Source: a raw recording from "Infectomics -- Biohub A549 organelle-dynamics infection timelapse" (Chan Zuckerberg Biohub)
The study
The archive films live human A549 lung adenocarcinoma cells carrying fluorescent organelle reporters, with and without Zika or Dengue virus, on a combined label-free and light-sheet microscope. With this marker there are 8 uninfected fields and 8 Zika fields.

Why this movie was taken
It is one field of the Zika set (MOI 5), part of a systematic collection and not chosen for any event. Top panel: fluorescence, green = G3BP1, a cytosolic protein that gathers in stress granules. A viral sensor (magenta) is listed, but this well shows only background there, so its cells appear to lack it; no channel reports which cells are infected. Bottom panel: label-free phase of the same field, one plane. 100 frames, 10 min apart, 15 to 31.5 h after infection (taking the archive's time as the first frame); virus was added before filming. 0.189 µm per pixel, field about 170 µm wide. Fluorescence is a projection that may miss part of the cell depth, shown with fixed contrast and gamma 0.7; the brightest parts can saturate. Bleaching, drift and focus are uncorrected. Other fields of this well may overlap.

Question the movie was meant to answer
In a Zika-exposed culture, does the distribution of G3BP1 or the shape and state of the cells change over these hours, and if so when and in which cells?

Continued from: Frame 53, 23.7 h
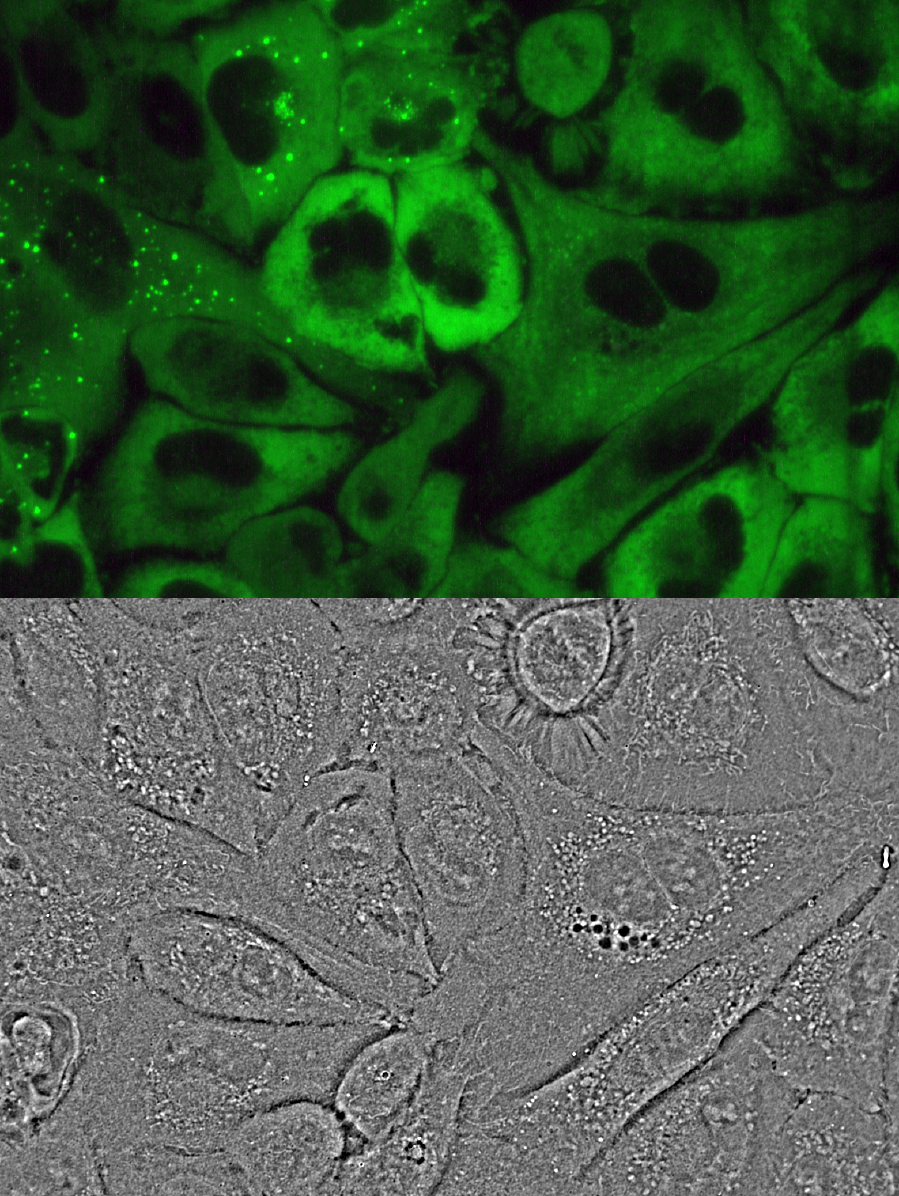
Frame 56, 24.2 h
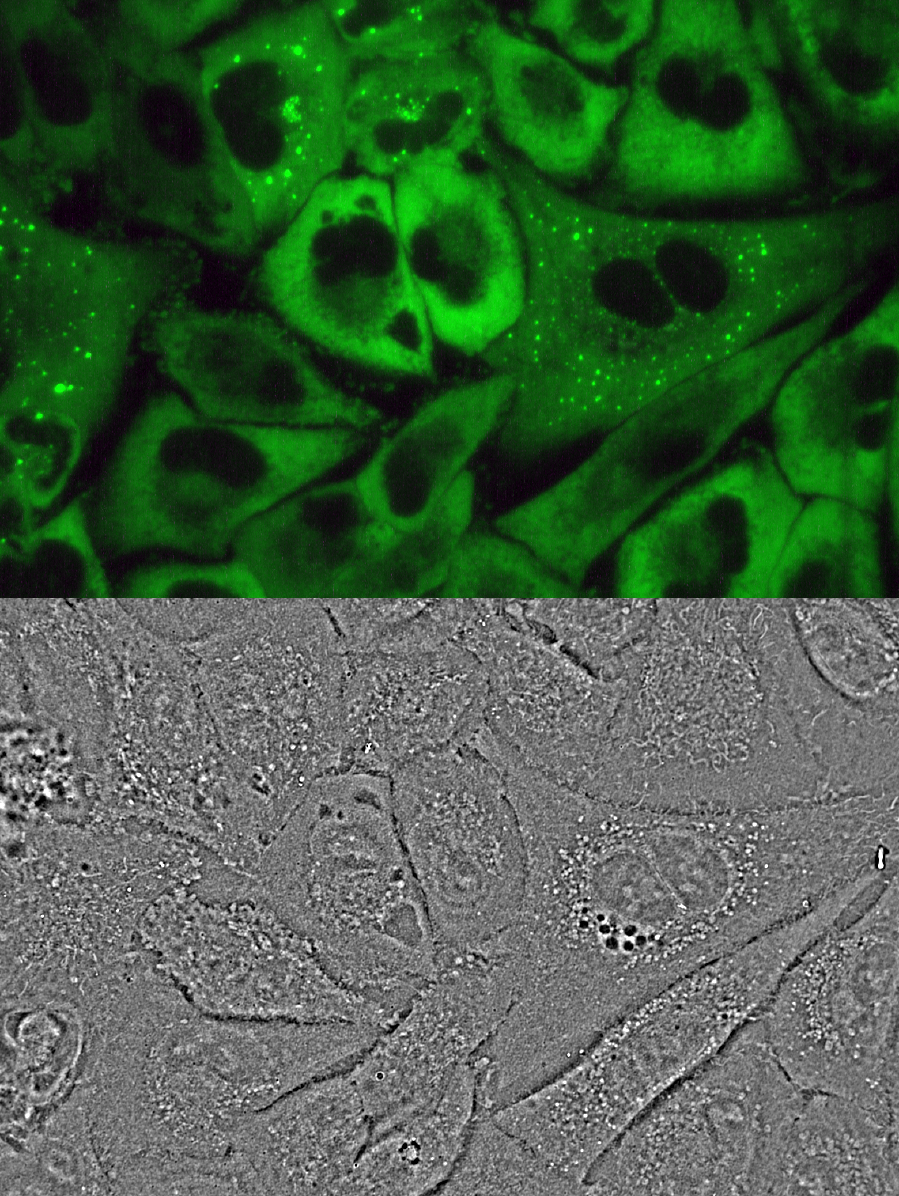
The binucleate cell has entered a second stress-granule cycle, about seven hours after clearing its first. Its cytosol is smooth at 23.7 h; puncta appear throughout it by 23.8 h and enlarge by 24.2 h, while neighbours stay smooth. A second translation stall fits oscillating PKR and GADD34, as in hepatitis C infection, but infection remains unproven here.

The large dim cell collapses after eight granular hours. Its sheet withdraws abruptly from beside the bright pair by 23.8 h, a blebbing mass replaces it in phase, and its nucleus is no longer evident by 24.2 h: probably death. The neighbouring field-edge cell stays spread and granular, so the two responders part company. The adjoining spindle cell turns ragged and bleb-studded, from its own injury or the neighbour's remnants.

The rounded cell divides without visible granules, and its daughters respread. The bright left cell's G3BP1-free spaces sharpen and match smooth phase compartments, favouring vacuoles; Zika induces ER-derived vacuoles in other cells [PMC6971992].

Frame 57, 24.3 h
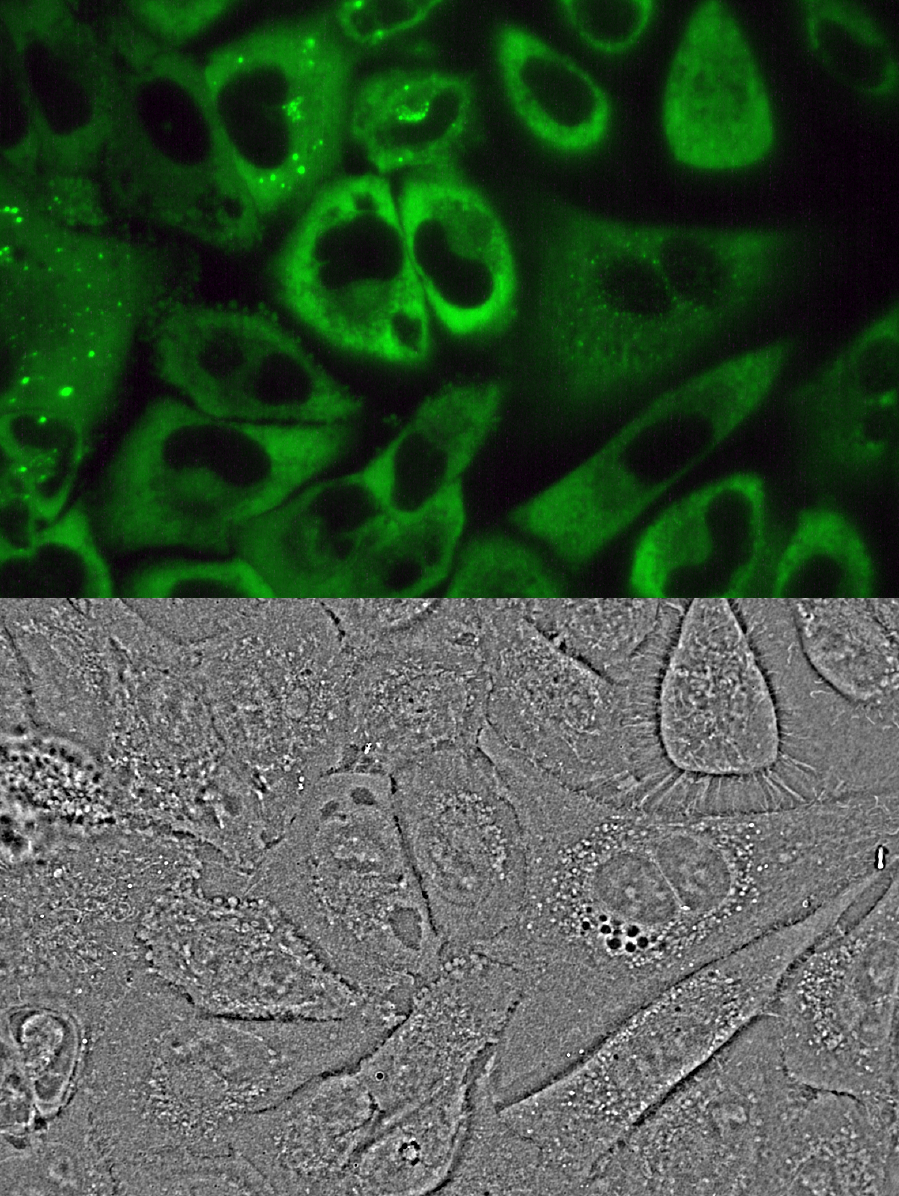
A cell at the upper right appears to be entering mitosis. Its lobed, G3BP1-free nucleus was distinct at 24.2 h; ten minutes later G3BP1 fills that space, consistent with nuclear-envelope breakdown, and in phase the cell has contracted into a teardrop anchored by a fringe of retraction fibres. No granules are visible in it. A deeply indented nucleus therefore does not prevent mitotic entry, and it remains weak evidence for infection.

The binucleate cell appears to lose most of its granules, but its edges blur while phase shows it still fully spread, so a shift in fluorescence focus could hide them. I would not yet say that its second cycle is ending. The third and fourth granular cells keep bright condensates.

This focal plane reveals two separate G3BP1-free ovals in the ragged spindle cell, supporting furrow regression into a binucleate cell, although one could be a vacuole. The bright left cell's probable vacuoles persist.

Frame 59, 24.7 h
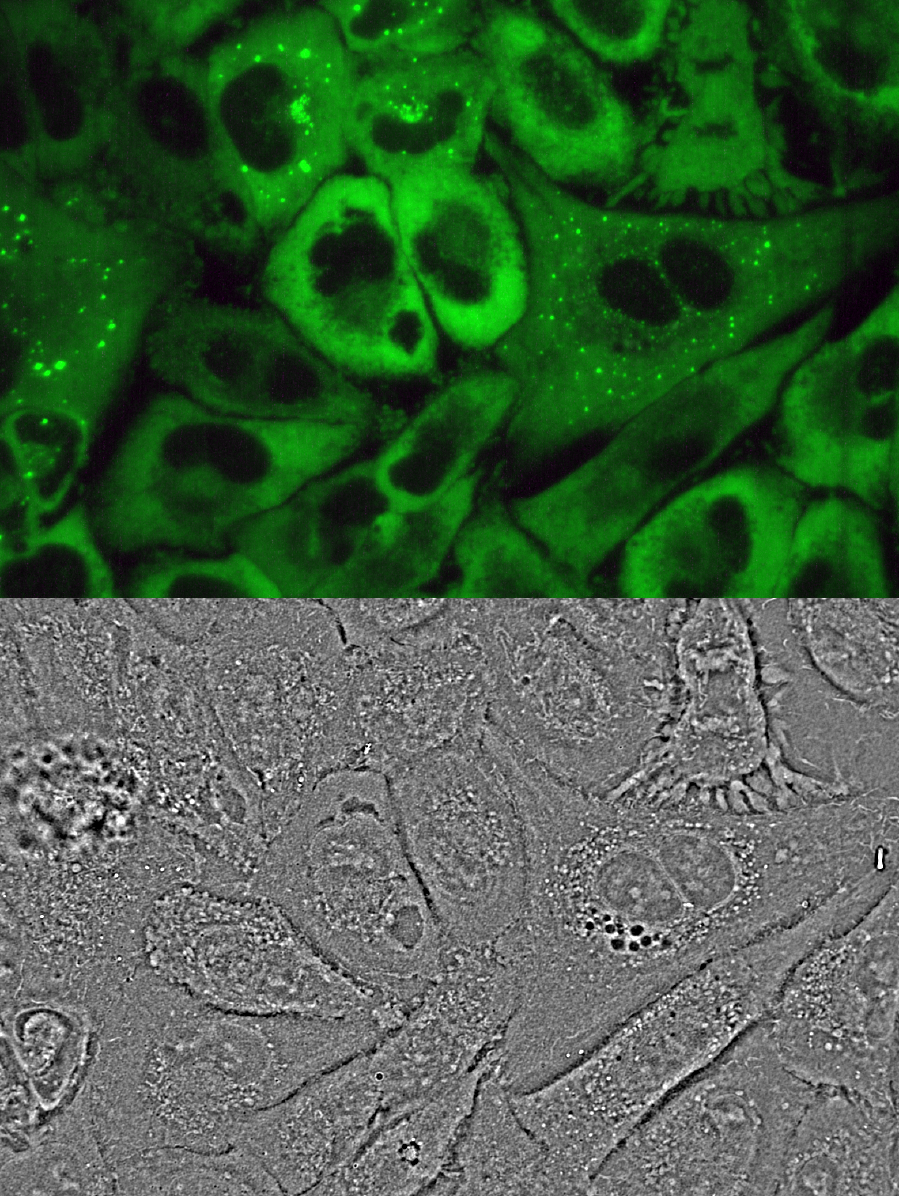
The cell at the upper right goes through metaphase into anaphase. Its chromosomes, which exclude G3BP1, form a single bar across the cell at 24.5 h and two separated parallel bars by 24.7 h. Chromosome separation about half an hour after its nucleus was last distinct implies prompt satisfaction of the spindle checkpoint and APC/C activation. Its lower margin broadens into finger-like protrusions, probably respreading along its retraction fibres before cleavage is visible. It still shows no stress granules.

The binucleate cell remains in its second stress-granule cycle. Discrete condensates reach from around the nuclei to the periphery and brighten by 24.7 h as fluorescence focus reaches its thin cytoplasm, so the apparent loss at 24.3 h was a focus effect. Translation is therefore probably still restrained.

The third, fourth and field-edge cells also stay granular. The ragged spindle cell keeps its two ovals, strengthening the binucleate reading. The dim neighbour left of the third cell, still granule-free, opens G3BP1-free spaces near its lower margin that match smooth compartments in phase: another probable vacuolating cell, bordering the gap left by the dead one.

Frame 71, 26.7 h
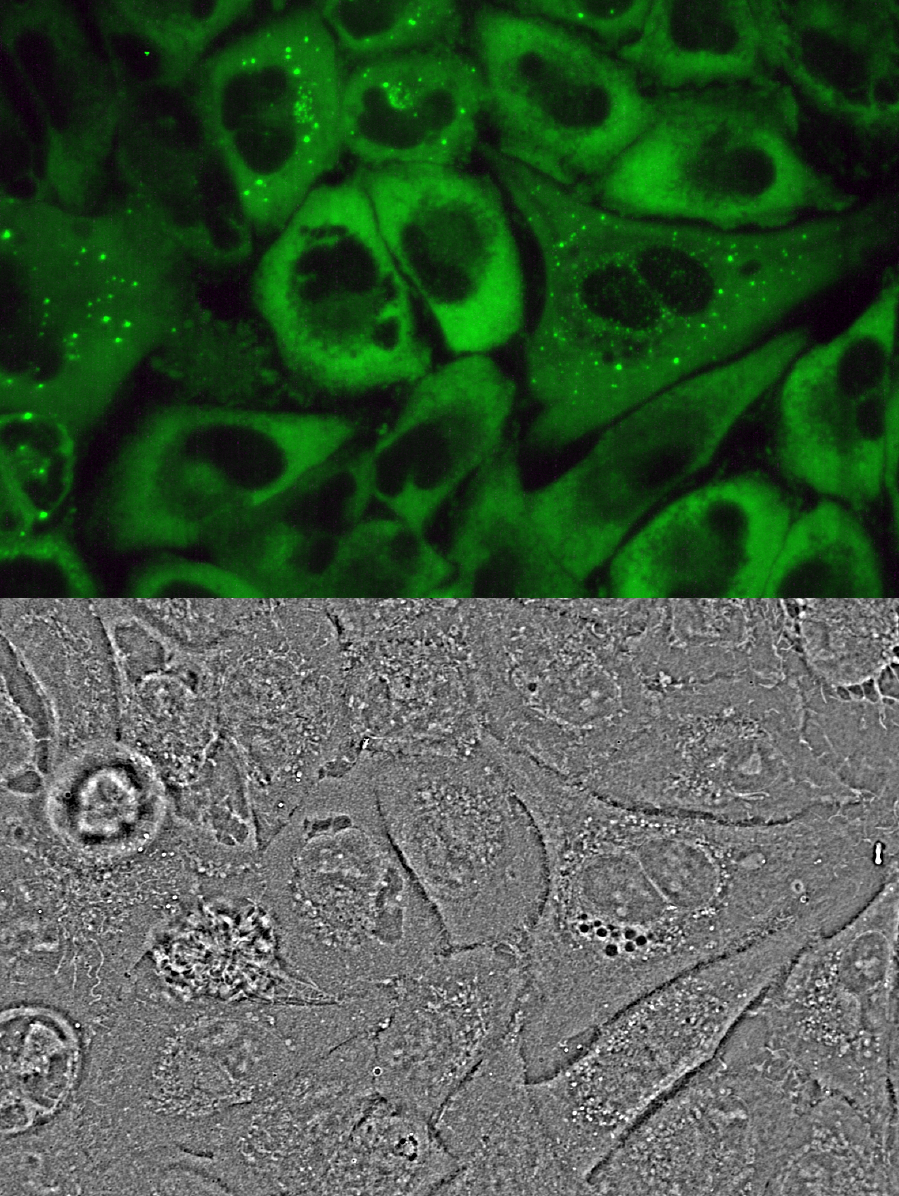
The ragged, probably binucleate spindle cell dies, two to three hours after its neighbour. From 24.8 h it carries small G3BP1 puncta around its nuclei, a modest granule response. Still spread at 26.0 h, by 26.2 h it has collapsed into a blebbing mass, its nuclear outlines then lost and its G3BP1 fading to a faint mottle. The blebbing suggests apoptosis; so sharp a G3BP1 loss suggests leakage through a permeabilised membrane, though shrinkage out of the imaged depth could contribute. Its raggedness was thus probably its own injury. The first dead cell's remains now appear as a round body with little G3BP1.

The binucleate cell's second granule cycle has lasted nearly three hours, longer than the visible part of its first, suggesting slower translational recovery. The third, fourth and field-edge cells also stay granular. A cell at the top edge, probably a daughter of the rounded cell, gains large granules by 25.8 h, and the lower-left corner cell gains fine ones by 26.5 h.

The upper-right division yields respread, granule-free daughters by 25.0 h. The bright left cell's probable vacuoles change shape, but the cell remains intact.

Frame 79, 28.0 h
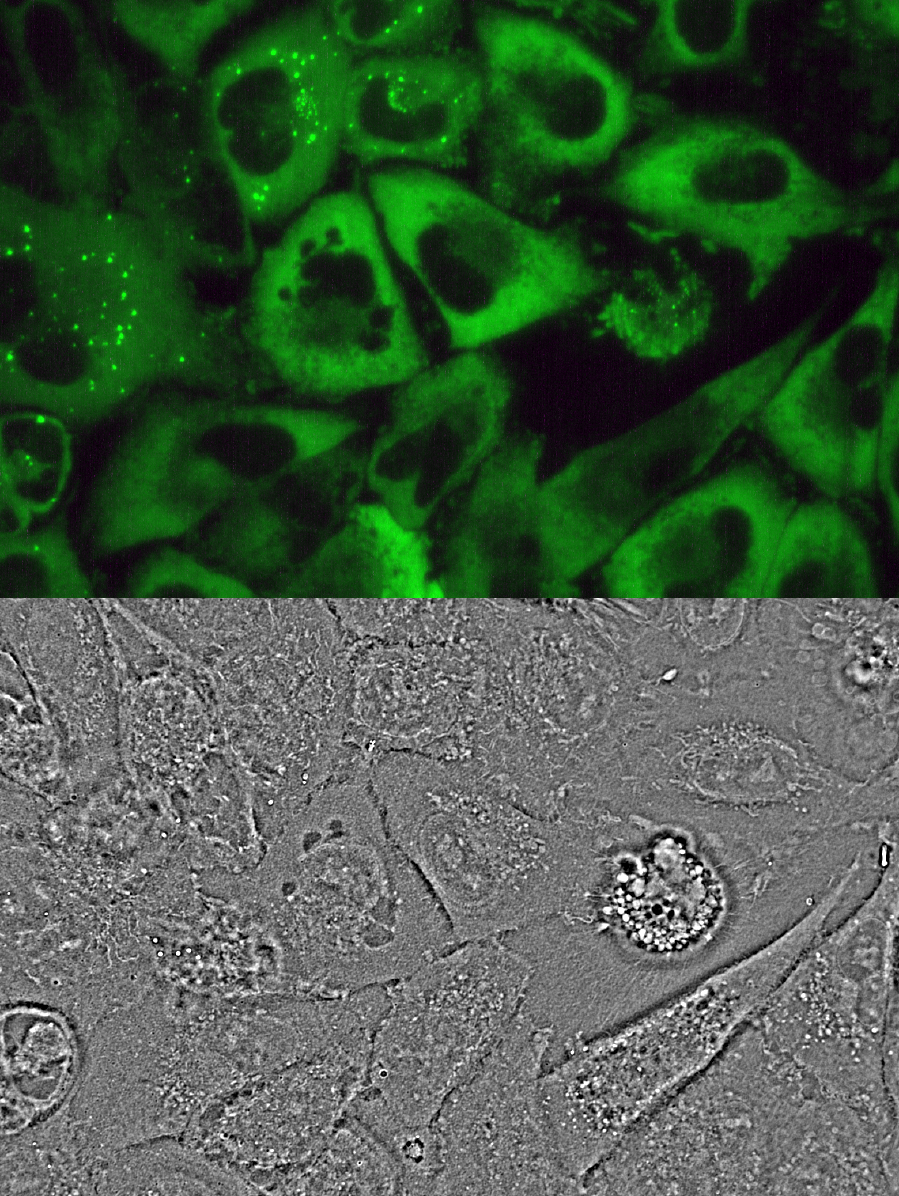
The binucleate cell dies during its second stress-granule cycle. Flat, with intact nuclei, at 26.7 h, it collapses into a blebbing mass within ten minutes, probably by apoptosis, in which caspase-cleaved ROCK1 drives actomyosin contraction. Blebs persist beyond an hour and the mass keeps its G3BP1, so its membrane probably holds better than the spindle cell's did. By 28.0 h it is compact, phase-dense and dimmer, with a few bright puncta that may be surviving granules or crowded protein. My reading of a slow translational recovery now looks wrong: this second stall never visibly resolved.

Deaths spread. A cell at the upper-right edge, in which phase-smooth pockets had been opening, collapses by 27.3 h without clear granules, and the granular top-edge cell contracts by about 28 h. The vacuolated neighbour of the third cell becomes granular at 26.8 h. The third, fourth and field-edge cells remain granular and alive.

Granule-free cells take up space: the bright pair's right cell and the cell above the dying one extend into the gap, and a strongly G3BP1-expressing cell crawls in from below. The left cell's probable vacuoles become rounder.

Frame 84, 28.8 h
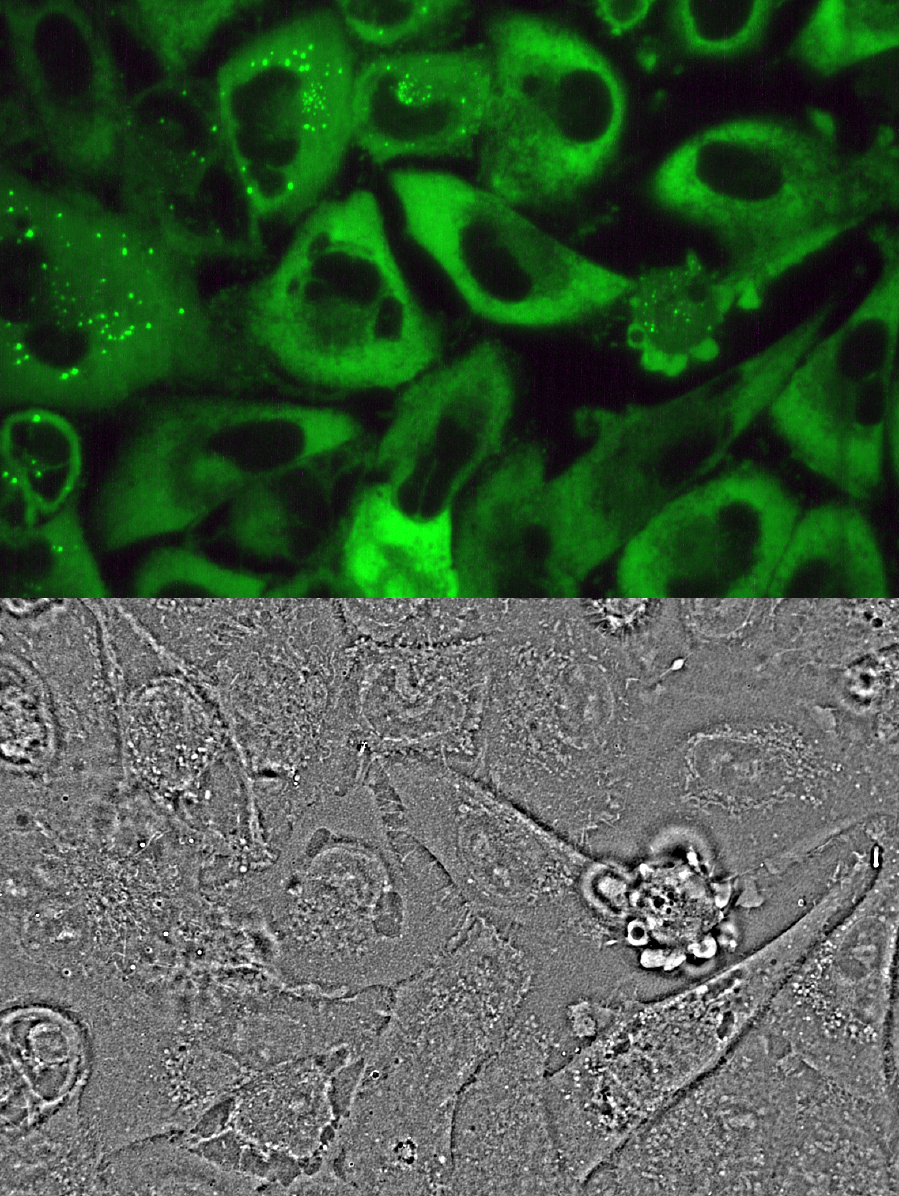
The dying binucleate cell resumes vigorous blebbing about two hours after its collapse, so it is not yet inert. Bulges first swell at its upper edge, then surround it. By 28.8 h those along the lower rim hold smooth G3BP1, brighter than the central body, while fewer puncta remain inside. Actomyosin contraction is probably squeezing cytosol into blebs whose membrane still retains protein; the lost puncta may have dissolved or moved out of focus.

The bright pair separates: the right cell's tip reaches the dying cell as its rear withdraws, leaving retraction fibres between the partners, as in directed migration. The left cell's vacuoles become fewer and larger around the nucleus, probably by fusion. Below it, a dim granule-free cell develops similar G3BP1-free, phase-smooth compartments around its granular centre, so vacuolation too is spreading through the sheet.

The third and fourth cells remain granular; the fourth still holds a dense cluster in its nuclear hollow, with other condensates toward its periphery. The field-edge cell keeps its granules, and the small edge cell keeps granules in the thin rim around its large vacuoles.

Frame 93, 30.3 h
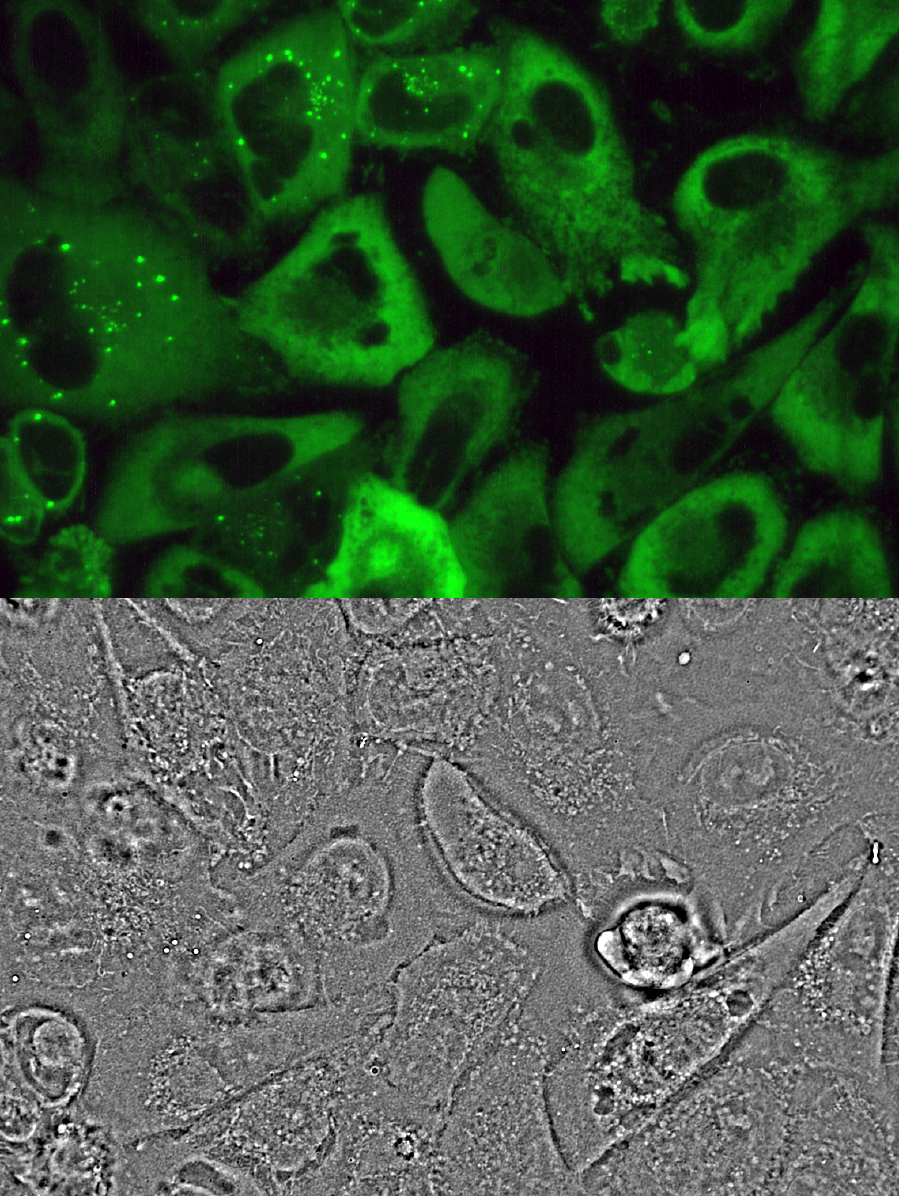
The bright pair's former right cell has probably entered mitosis. At 30.0 h it still had a distinct nucleus and a tip reaching the dying cell; by 30.3 h it has contracted into a smooth bean and G3BP1 fills most of the nuclear space, as after envelope breakdown. Early death could also contract it, but it neither blebs nor forms granules.

The cell above and the right-hand neighbour extend ruffled lamellipodia into the gap, the latter reaching the dying cell, whose blebs become fewer and broader while retaining G3BP1. The lower-left corner cell, granular for more than two hours, collapses into a blebbing body by 29.2 h, probably dying.

The dim cell below the vacuolated one develops puncta from 29.2 h, another late granule response, as its smooth compartments shrink; either that swelling was transient or the compartments were not true vacuoles. The lower-right elongated cell instead gains G3BP1-free, phase-smooth compartments, probably vacuoles, without granules. The fourth cell's juxtanuclear cluster loosens but persists. The third and field-edge cells and the small vacuolated edge cell remain granular.

